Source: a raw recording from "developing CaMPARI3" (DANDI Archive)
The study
CaMPARI is a fluorescent calcium sensor that violet light converts permanently from green to red while calcium is high. It also dims reversibly when it binds calcium, the opposite sign to GCaMP. The authors expressed CaMPARI1 and candidate variants in mice with viral vectors and compared them by two-photon imaging of the living visual cortex.

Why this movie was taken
It is one of many recordings made to compare variants. Mouse phpV15-4 (P60) received CaMPARI1 variant 15 by retro-orbital injection of a PHP.N-capsid virus. It was imaged at 950 nm, 160 µm deep by the recording's name, during visual stimulation of unstored type and timing. Left: fluorescence; a calcium rise darkens it. Right: same area, fall below each pixel's 85th percentile in this clip, in noise units (1 black, 10 white); a calcium rise appears white. Faint flickering mottle is noise; movement, bleaching, stray light or vessel shadows can also show. The clip lasts 59.6 s, 150 frames, 0.4 s apart, each averaging 12 raw frames, with smoothing in time and space, so fast events are blurred. It is a 172x172 px crop of a 512x512 field, enlarged twofold, placed using the authors' traces, so not a random sample. No motion or bleaching correction; scale not recorded; the picture may be rotated or mirrored.

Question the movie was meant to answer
Does this variant's fluorescence change during visual stimulation, and if so where, when and how clearly above noise?

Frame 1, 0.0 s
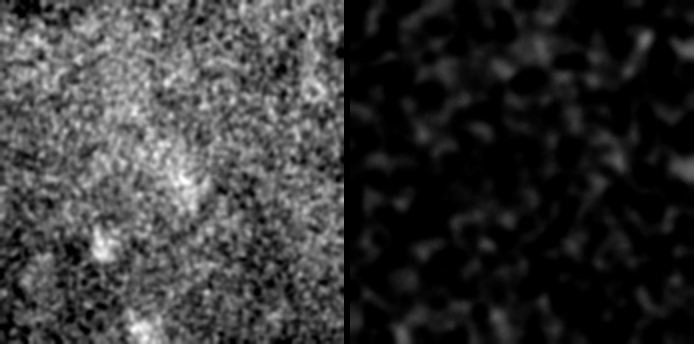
Neurons in the superficial visual cortex of a living mouse, probably upper layer 2/3 at this depth, are at or near rest with respect to any calcium signal this sensor can resolve. They lie in a dense neuropil of axons and dendrites, which likely supplies most of the diffuse, grainy fluorescence. A few brighter patches are probably cell bodies or thick processes with more sensor. One small ring with a dark centre and a faint strand leaving it could be a soma with its dendrite, since CaMPARI is generally kept out of the nucleus, but at this noise level that is tentative.

When visual input drives a cortical neuron to spike, voltage-gated channels let calcium in, and pumps and buffers then clear it. Calcium-bound calmodulin in the sensor grips its partner peptide and dims the fluorophore, so an active cell should darken and then recover. Permanent conversion would additionally need violet light, and none is described here.

The experiment asks whether variant 15 dims visibly during stimulation. At this moment the fall map holds only weak, scattered mottle with no cell-shaped signal, so no activity stands out. A quiet baseline, sparse responses or low sensor brightness could each explain that.

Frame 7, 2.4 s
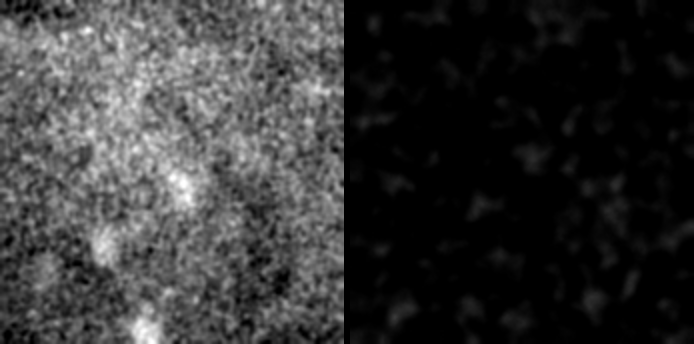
The neurons and neuropil stay near baseline, with no cell showing a calcium rise that stands out from the noise. Of the three brightest patches, probably somata or thick processes rich in sensor, two hold their brightness. The third, beside the central one, softens slightly around 1.2 s and is brighter again by 2.4 s. Its weak fall is no stronger than the mottle elsewhere, so a brief calcium rise, or the end of an earlier one, is only a guess. A strong burst should have left a compact, cell-shaped signal in the fall map. Instead, the map fades across the whole field to sparse mottle, so fluorescence now sits nearer its upper range.

That fading is too diffuse to read as particular cells clearing calcium. A slight drop in neuropil calcium is possible, but noisier early averages at the clip's edge could explain it as well, and uncorrected bleaching would also leave early frames relatively bright. The small ring noted earlier does not persist clearly, so its identification as a soma weakens. Without stimulus timing, this quiet could be a pre-stimulus baseline or activity too weak for variant 15 to report.

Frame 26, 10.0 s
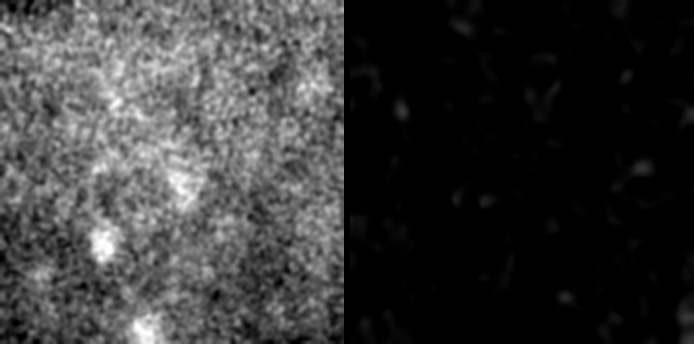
The neuropil dims slightly and reversibly in this interval, while no resolved cell shows a clear calcium rise. Fluorescence across the field falls a little from about 4.8 s, stays low until about 8.5 s and is back near its highest level by 10.0 s, as the mottle in the fall map rises and then clears. A modest calcium rise shared by many axons and dendrites would dim the sensor this way. Extra blood absorbing light, or a slight focal shift, would look similar.

A small spot in the fall map at 6.4 s and slightly denser mottle at 7.6 s are both gone by the following samples. Neither matches a lasting dimming of a recognisable cell, so I would not read them as firing. The three brightest structures persist, and the one beside the central structure brightens gradually, so it at least is not active. The central one repeatedly appears elongated, with a fainter extension, so it may be a soma with a proximal dendrite, though a thick process alone is possible.

Recovery after the dip means bleaching is not dominating these first ten seconds. Spiking too sparse or brief for variant 15 to report after smoothing remains possible.

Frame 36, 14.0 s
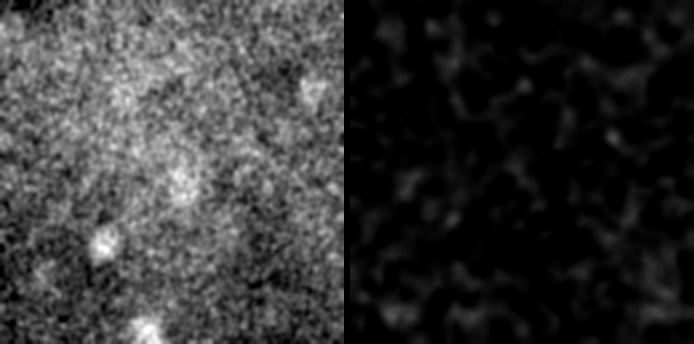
The neuropil dims slightly and diffusely late in this interval, but no single neuron shows a clear calcium rise. The tissue stays close to its brightest until about 12.0 s, with the fall map nearly empty. Weak mottle then builds from 12.8 to 14.0 s across the whole field. Many axons and dendrites taking up calcium together, as visual drive or a change in arousal could cause, would dim the sensor this broadly.

The central structure also loses contrast and its elongated extension after 12.0 s, yet the map shows no compact signal matching its shape, so I would not call this a firing soma. Meanwhile a small patch near the field's edge, faint earlier, stands out more clearly at 14.0 s. One structure blurring while another sharpens suggests a slight shift in focal depth, probably from brain movement, which could also produce the diffuse fall. Whether the dimming persists or recovers should help separate these readings.

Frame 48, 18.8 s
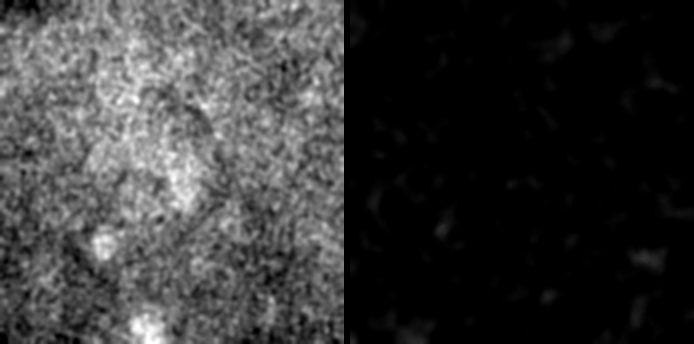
The bright structure between the edge patch and the central one probably takes up calcium weakly here, as a neuron firing a few spikes would. It sinks gradually from about 14.4 s, is dimmest at 17.2 to 18.0 s, and recovers much of its brightness by 18.8 s. The matching fall is modest, because the cell starts from its brightest level of the clip so far. It is compact, though, and by 18.0 s it persists while the surrounding map clears.

A second candidate is a compact, roughly soma-sized fall near the edge of the field, overlapping a faint patch. Visible at 14.0 s, it peaks near 15.6 s, shrinks by 16.4 s and is gone by 18.0 s. A few seconds of reversible dimming fits calcium binding followed by clearance and sensor release, though no distinct cell is resolved there. The patch also flickers, so tissue movement remains possible.

The diffuse fall clears by 18.0 s, arguing against bleaching. The central structure regains its elongation by 14.8 s while that fall persists, weakening my focal-shift explanation. A shared neuropil calcium rise remains possible, but unproven without stimulus timing.

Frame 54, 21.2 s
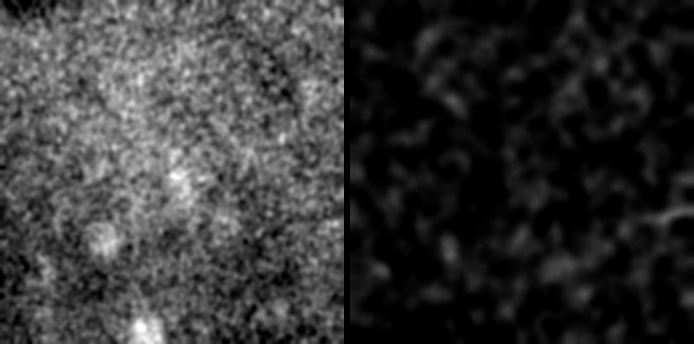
The neuropil dims broadly again, about 8 s after the dimming that began near 13 s, so something recurrent probably acts on the whole tissue. The fall map stays nearly empty until 20.0 s, then fills with diffuse mottle through 21.2 s. Shared input raising calcium in many axons and dendrites would dim the sensor this way. Blood flow is a serious rival: in other work drifting gratings dimmed even calcium-insensitive GFP in layer 2/3 of visual cortex, through changes in vessels that block light (PMC12119086).

The tissue shows no sideways displacement large enough to explain the dimming. The central structure narrows and fades, while the soma-sized structure beside it softens, so a slight focal shift cannot be excluded. A small fall appears at that soma's margin by 21.2 s, but it does not yet exceed the surrounding mottle.

The sharpest feature in the fall map is a thin line at the field's edge, which appears by 20.8 s. Its shape suggests a capillary, which lacks sensor, widening or moving into focus. A neurite dimming with calcium is possible, though it was not resolved beforehand as a brighter process.

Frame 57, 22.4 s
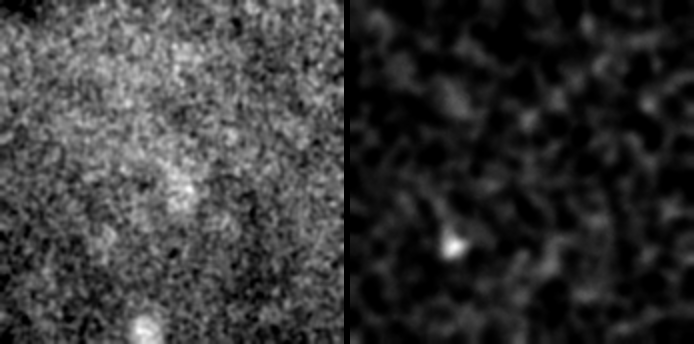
The soma-sized structure beside the central one is probably a neuron taking up calcium, making this the clearest candidate response so far. It is bright at 21.2 s and dims steadily until it barely stands out from the neuropil by 22.4 s. A compact fall within it strengthens in each sample and is still rising. Repeated spiking that brings in calcium faster than pumps clear it would leave more sensor calcium-bound, though temporal smoothing may stretch a quicker onset. A faint tail on the fall could be a proximal dendrite, but it is close to the mottle.

The neuropil dims further at the same time, but far less than the soma. The central and edge structures show no comparable fall, which favours a cell-specific response. Tissue movement still competes: thin, vessel-like dark features come and go nearby, and a cell leaving focus could also nearly vanish. Recovery in place would favour calcium, though a returning focus could mimic it.

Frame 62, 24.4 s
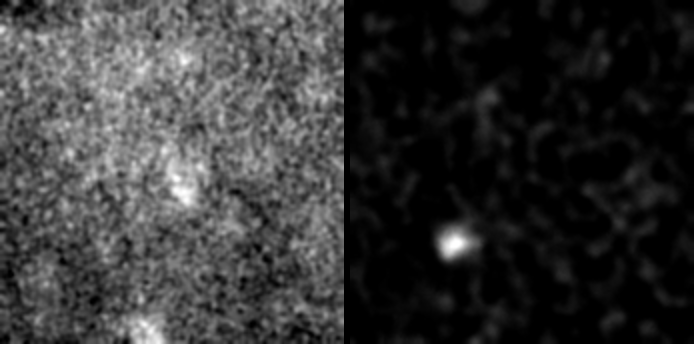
The neuron beside the central structure keeps its calcium high, and the response now looks more like activity than movement. Its soma stays sunk into the neuropil through 24.4 s, while the fall map signal widens from a small wedge to a rounded, roughly soma-sized patch. Most of that spread occurs by 24.0 s, so calcium binding is probably approaching a plateau, although the core reaches the map's white limit and could hide a deeper fall. Two seconds without recovery suggests continued spiking, or slow calcium clearance and slow release from the sensor.

The surrounding mottle fades by 24.4 s and the central structure brightens, so the neuropil recovers while this cell stays dim. That argues against bleaching or a field-wide focus shift, though local displacement remains possible because the central structure still changes shape. The structure at the field's edge dims slightly around 23.2 to 24.0 s with a weak fall, which could be a smaller response in a second cell but is near the noise. The faint tail on the neuron's fall disappears, weakening my dendrite suggestion at 22.4 s.

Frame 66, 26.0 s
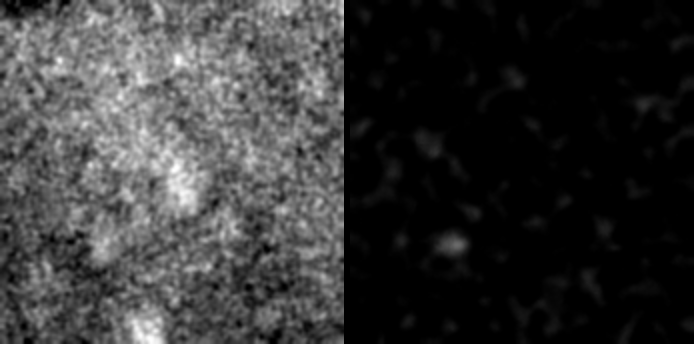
The responding neuron is now clearing calcium, so a rise and plateau are followed by the recovery expected after a burst of spiking. Its fall signal begins to weaken at 24.8 s and drops in every sample to a small remnant at 26.0 s, while the soma re-emerges from the neuropil in its original place from about 25.6 s. Firing has probably slowed, so pumps and exchangers remove calcium, calmodulin releases the peptide and the fluorophore brightens again. The recovery is only about half complete at 26.0 s, since the map's contrast makes weak falls look smaller than they are. CaMPARI1 is known to release calcium slowly (PMC6202339), so the sensor itself may lag the cell, and smoothing prevents reading true kinetics.

The remnant suggests that much of the sensor is still calcium-bound. Return in place argues against bleaching and strengthens the case for calcium. Movement is not excluded, because the central structure lengthens and broadens from 25.2 s and a dark band sharpens beside the neuron by 26.0 s. Still, no comparable compact fall appears elsewhere, so variant 15 probably reported one cell's activity well above noise, though its link to a stimulus is untested.

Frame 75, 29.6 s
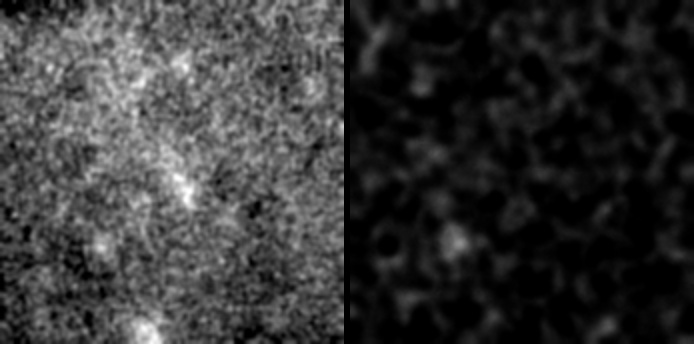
The responding neuron clears calcium only slowly, then probably begins another, weaker rise before it has fully recovered. The remnant in its soma fades from 26.4 s but still stands above the field at 28.4 s, and is lost at 28.8 s only because the mottle around it strengthens. The soma stands out in its original place, yet it has not regained the brightness it had before the large response. Slow residual calcium extrusion, a few late spikes or slow sensor release would produce such a tail. By 29.6 s a compact fall has grown again over the same soma, which looks smaller and fainter.

The neuropil dims too, with mottle spreading across the field from 28.8 s, and the central structure narrows. A similar dimming preceded the large response near 21 s, and others began around 5 and 13 s. A spacing of roughly 8 s could reflect repeated visual stimulation driving shared neuropil input and this cell, but without stimulus timing these episodes are only suggestive. Recurrent blood-flow changes or brain movement could also produce them, so the cell's signal needs to outgrow the surrounding mottle.

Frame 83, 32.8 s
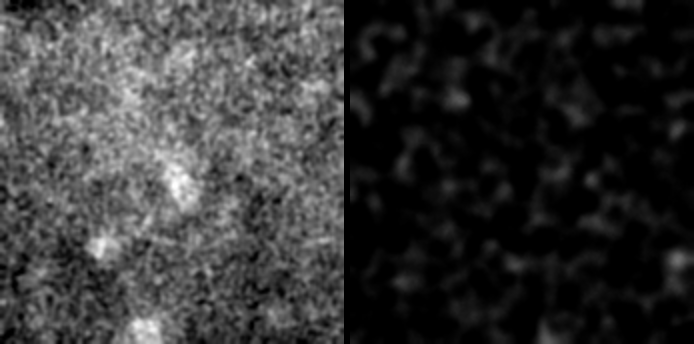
The neuron's newest calcium rise stays weak, stalls and then clears, consistent with fewer spikes than in the large response. Its fall stays compact and soma-sized through 30.0 s, shrinks to a small core by 30.8 s, lingers through 31.6 s and is lost in the mottle by 32.4 s. The soma stays visible but looks softer at 30.8 to 31.2 s, then stands out brightly and compactly by 32.4 s, as expected when calmodulin gives up calcium and the sensor brightens.

The neuropil mottle thins after 30.4 s while the cell's fall persists, so the cell modestly passes the test I set at 29.6 s. Still, this signal never approaches the earlier peak, and the central structure broadens as the soma recovers, so movement could contribute. A repeat in the same soma supports variant 15 reporting real activity, but does not establish that a stimulus drove it. The smaller spot beside it at 31.2 to 31.6 s matches no resolved cell.

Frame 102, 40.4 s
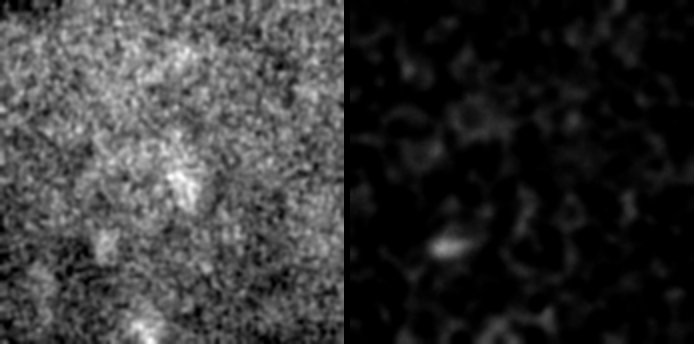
The same neuron goes through another calcium rise, in two bouts of similar strength, after several quiet seconds in which its sensor stayed largely calcium-free. Its soma is bright and the fall map nearly empty until about 36.4 s. The neuropil then dims diffusely, and a compact fall grows on the soma to a first peak at 38.0 s, as the cell narrows and fades. The fall weakens by 39.2 s without clearing, then returns by 40.4 s as a broader, elongated signal. Two bouts of spiking, with calcium only partly cleared between them, would produce this, though slight movement could reshape the signal.

The mottle is thinner at the second peak than at the first, favouring cell-specific calcium. The elongation could include a proximal dendrite. A fall on the central structure's upper extension at 38.0 s is gone by 39.2 s, so it is not a convincing second responder. The structure at the field's edge dims around 40.4 s with a weak fall of its own, which makes it a better candidate.

Diffuse dimming has now recurred with onsets near 5, 13, 21, 29 and 37 s, strengthening the case for a repeated stimulus, although recurrent blood-flow changes or movement remain possible.

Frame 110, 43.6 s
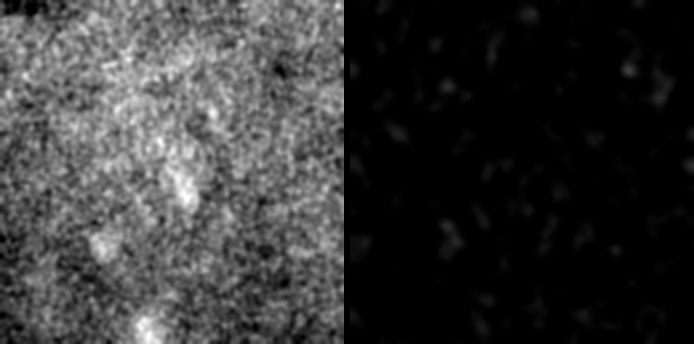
The neuron's calcium falls quickly at first and then lingers, so spiking probably stopped abruptly while the last calcium, or the sensor's own release of it, took longer. The fall in its soma is already rounder and weaker by 40.8 s, and much of it is gone by 41.6 s as the soma brightens in place. A faint remnant then holds on the cell through 43.2 s, when the rest of the map is nearly empty, and fades by 43.6 s. The soma only partly brightens over that time. A drop followed by a weak tail resembles the recovery from the large response.

The neuropil's diffuse dimming also clears by 41.6 s, so shared input, blood flow or movement could link the two. However, the central structure broadens at 41.6 to 42.0 s and then narrows by 43.2 s, and a small bright spot appears near it, all without renewed strong dimming of the neuron. Such apparent focus changes therefore do not always produce its signal, which modestly favours calcium. The edge structure's weak fall also clears by about 42 s.

The elongation at 40.4 s vanished by the next sample, weakening my dendrite suggestion.

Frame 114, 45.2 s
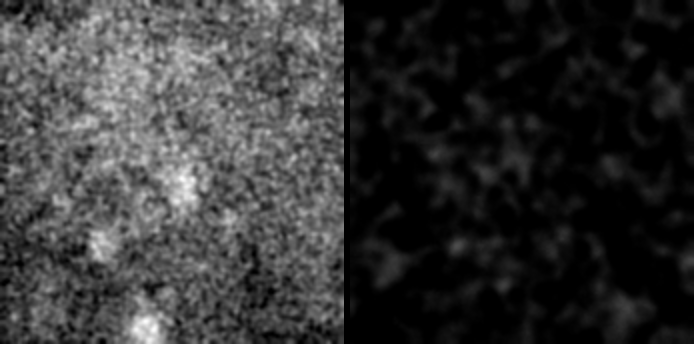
The neuropil begins another broad dimming on roughly the expected schedule, while the responding neuron shows only a possible first trace of calcium entry. The tissue is near its brightest at 44.0 to 44.4 s, with the neuron's remnant gone and its sensor presumably mostly calcium-free. Weak mottle appears at 44.8 s and spreads across the field by 45.2 s, extending the series of onsets near 5, 13, 21, 29 and 37 s. A spacing of about 8 s fits shared visual drive to many axons and dendrites, though repeated blood-flow changes or movement could keep the same rhythm.

A small fall sits at the neuron's margin at 45.2 s as the soma looks slightly smaller, much as its large response began, but it barely exceeds the mottle. The central structure loses its upper extension, with only a loose matching fall, so a focal shift is as likely there as calcium. Only a compact fall that outgrows the surrounding mottle would support a further response.

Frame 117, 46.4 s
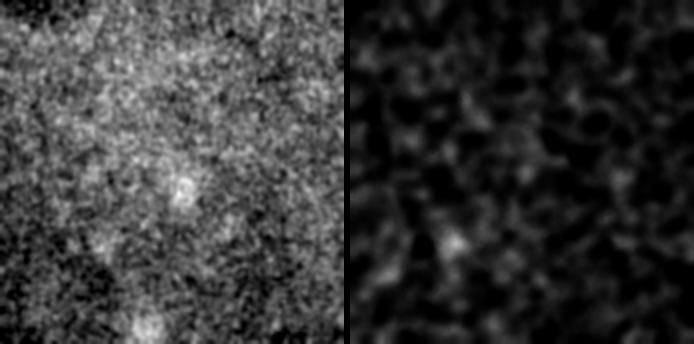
The neuron is probably mounting a fifth calcium rise, with calcium entering faster than pumps clear it. The small fall at its margin strengthens in every sample from 45.6 s and by 46.4 s covers much of the soma, which fades from a compact bright body to a faint remnant. The fall now clearly exceeds the surrounding mottle, passing the test I set at 45.2 s. It is still growing, so its peak and recovery remain unseen.

The neuropil dims more broadly through 46.0 s and then roughly holds while the cell's fall continues to grow. That order fits shared input followed by stronger spiking in this cell, although temporal smoothing makes fine timing unsafe.

Movement remains a rival: a curved fall also strengthens near the field's edge without matching a resolved cell, and the central structure narrows into a small ring. That ring could be a soma with a sensor-poor nucleus, but noise could produce it too.

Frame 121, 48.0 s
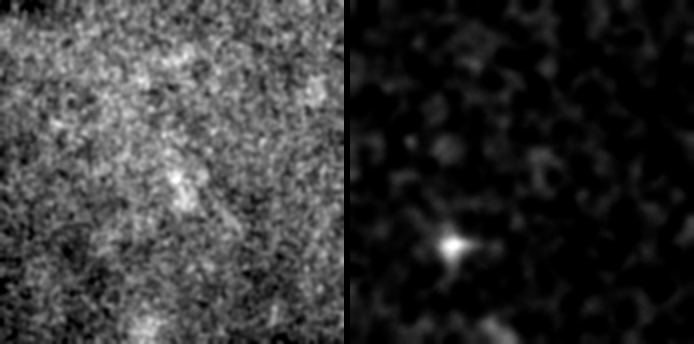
The neuron's fifth calcium rise grows into a strong response comparable to the large one near 24 s, probably because sustained spiking keeps calcium entry ahead of clearance. Its fall climbs fastest from 46.4 to 47.2 s, then levels off through 48.0 s as the last trace of the soma sinks into the neuropil. The core is at the map's white limit, so a deeper fall could be hidden.

The neuropil recovers while this cell stays dim, and the curved fall noted at 46.4 s is gone by 47.6 s, both favouring calcium in this neuron over widespread movement. The central structure also regains its upper extension without losing the neuron's signal. Short points on the fall may be proximal dendrites, but their shape changes between samples.

The bright structure at the field's edge is now a plausible weaker second responder. It visibly dims, and from 46.8 s an overlapping, partly arc-shaped fall persists more strongly than any in the rest of the field apart from the neuron's. A sensor-poor nucleus could leave such a rim. The structure stays in place as it dims, which makes sideways displacement less likely, but the crop cuts through it and a focal change remains possible.

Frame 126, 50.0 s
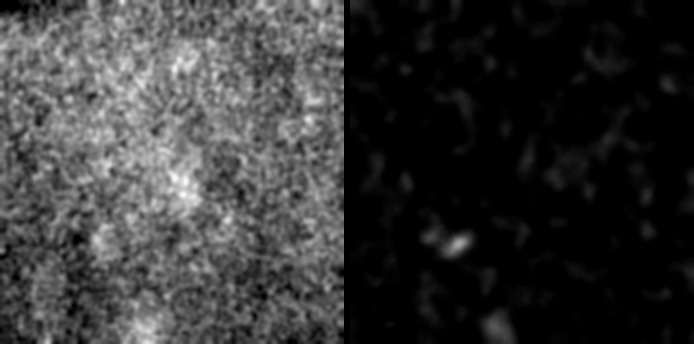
The neuron is clearing calcium from its fifth response, probably because firing has slowed and pumps and exchangers now outpace entry. Its fall weakens gradually from 48.4 s, while the soma begins to re-emerge near its original place at 49.6 s and is distinct by 50.0 s. This decline starts more slowly than the one near 25 s, so a few late spikes may have kept some calcium coming in, though smoothing limits that comparison.

Recovery is incomplete and uneven: an elongated fall remains on one flank of the soma, with a much weaker patch on the other. Some sensor may still be calcium-bound there, but a slightly shifted or narrower cell profile would leave similar edges.

The neuropil map empties further while the cell's signal persists, again favouring cell-specific calcium. The edge structure also stays dimmer than before this episode, with an overlapping fall that changes from an arc to a compact patch. It too outlasts the neuropil's dimming, as a second, weaker responder would, though a focal change is not excluded.

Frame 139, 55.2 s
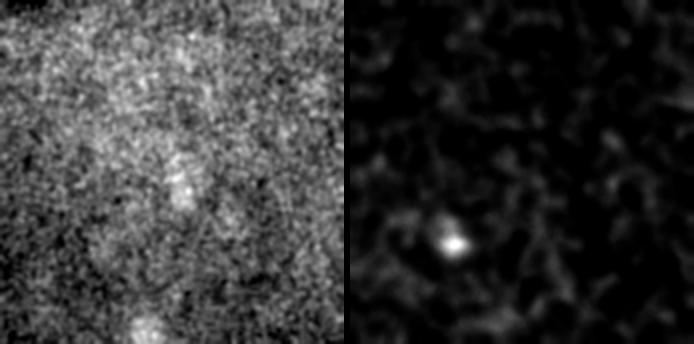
The neuron finishes clearing calcium, rests for about two seconds, and is now probably in a sixth calcium rise. The flank signals left at 50.0 s are nearly gone by 50.8 s and lost by 51.6 s, while the soma stands out brightly, so this recovery ended without the slow tail seen after the large response near 24 s. From 53.2 s a compact fall grows over the soma, which is faint by 54.4 s and lost in the neuropil by 55.2 s, as expected if spiking again brings in calcium faster than pumps remove it. The core reaches the map's white limit and no recovery is visible yet.

The neuropil starts dimming around 53 s, extending the 8 s rhythm. Earlier CaMPARI recordings in visual cortex used 4 s gratings with 4 s of grey screen as one timing (PMC9871923), so visual drive is a natural guess. Responses of unequal size could reflect different stimuli or trial-to-trial variability. The edge structure recovers by about 51.6 s and dims again, more weakly than the neuron, from about 53 s, which strengthens its case as a second responder. A weaker lobe on the neuron's fall lasts three samples, so a proximal dendrite is possible, though none is resolved. Rhythmic movement or blood-flow change remains a rival.

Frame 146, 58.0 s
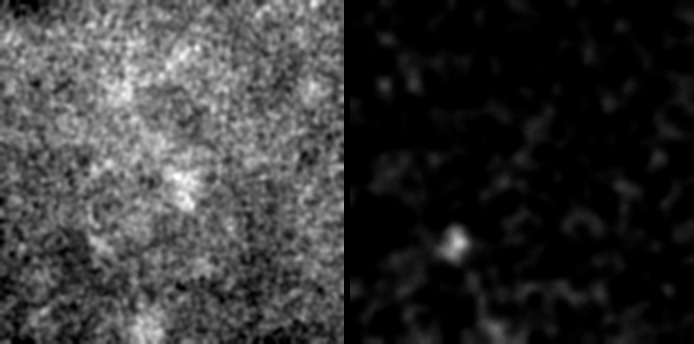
The neuron passes the peak of its sixth calcium rise and begins clearing, probably as spiking slows and extrusion overtakes entry. Its fall is strongest and roundest near 55.6 to 56.4 s, then weakens gradually through 58.0 s. Only a faint patch has reappeared at the soma's flank, so much of the sensor is probably still calcium-bound. This decline resembles the slow start of the one after the fifth response more than the quicker start near 25 s, perhaps because some firing continues.

The neuropil map clears while the cell's signal persists, again favouring calcium in this neuron over field-wide dimming from movement or blood flow. The upper lobe merges with the soma, lengthens at 56.8 s and is then lost, so it remains weak evidence for a dendrite.

The edge structure reaches its deepest dimming near 56.4 s, with a compact overlapping fall, and stays dim through 58.0 s. It has now dimmed alongside this neuron repeatedly and has not shifted sideways, so a second, weaker responder is more likely than before, although a slight focal change could do the same.

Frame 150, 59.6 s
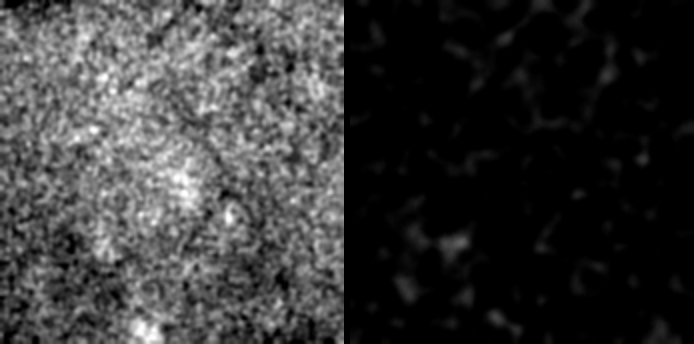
The neuron is still clearing calcium from its sixth response, with more than half of the fall recovered, probably because pumps and exchangers have outpaced entry as firing subsided. Its fall weakens in every sample from 58.0 s to a small, uneven remnant at 59.6 s, while the soma re-emerges as a soft patch. It has not regained its resting contrast, so some sensor may still be calcium-bound, and the clip ends before full recovery. Reaching this point takes over three seconds, against about two for the same brightness after the large response near 24 s. The edge structure brightens from 58.4 s and has largely recovered by 58.8 s.

A small spot brightens beside the central structure as thin, vessel-like dark lines sharpen around it, suggesting another slight focal shift, although noisier averages at the clip's edge contribute grain. The field's nearly empty map argues against substantial bleaching.

Variant 15 therefore probably reported repeated, reversible calcium rises in one neuron, three clearly above noise and three weaker. The edge structure is a probable but unproven weaker second responder. Movement, blood-flow changes and the missing stimulus timing leave visual drive unproven.

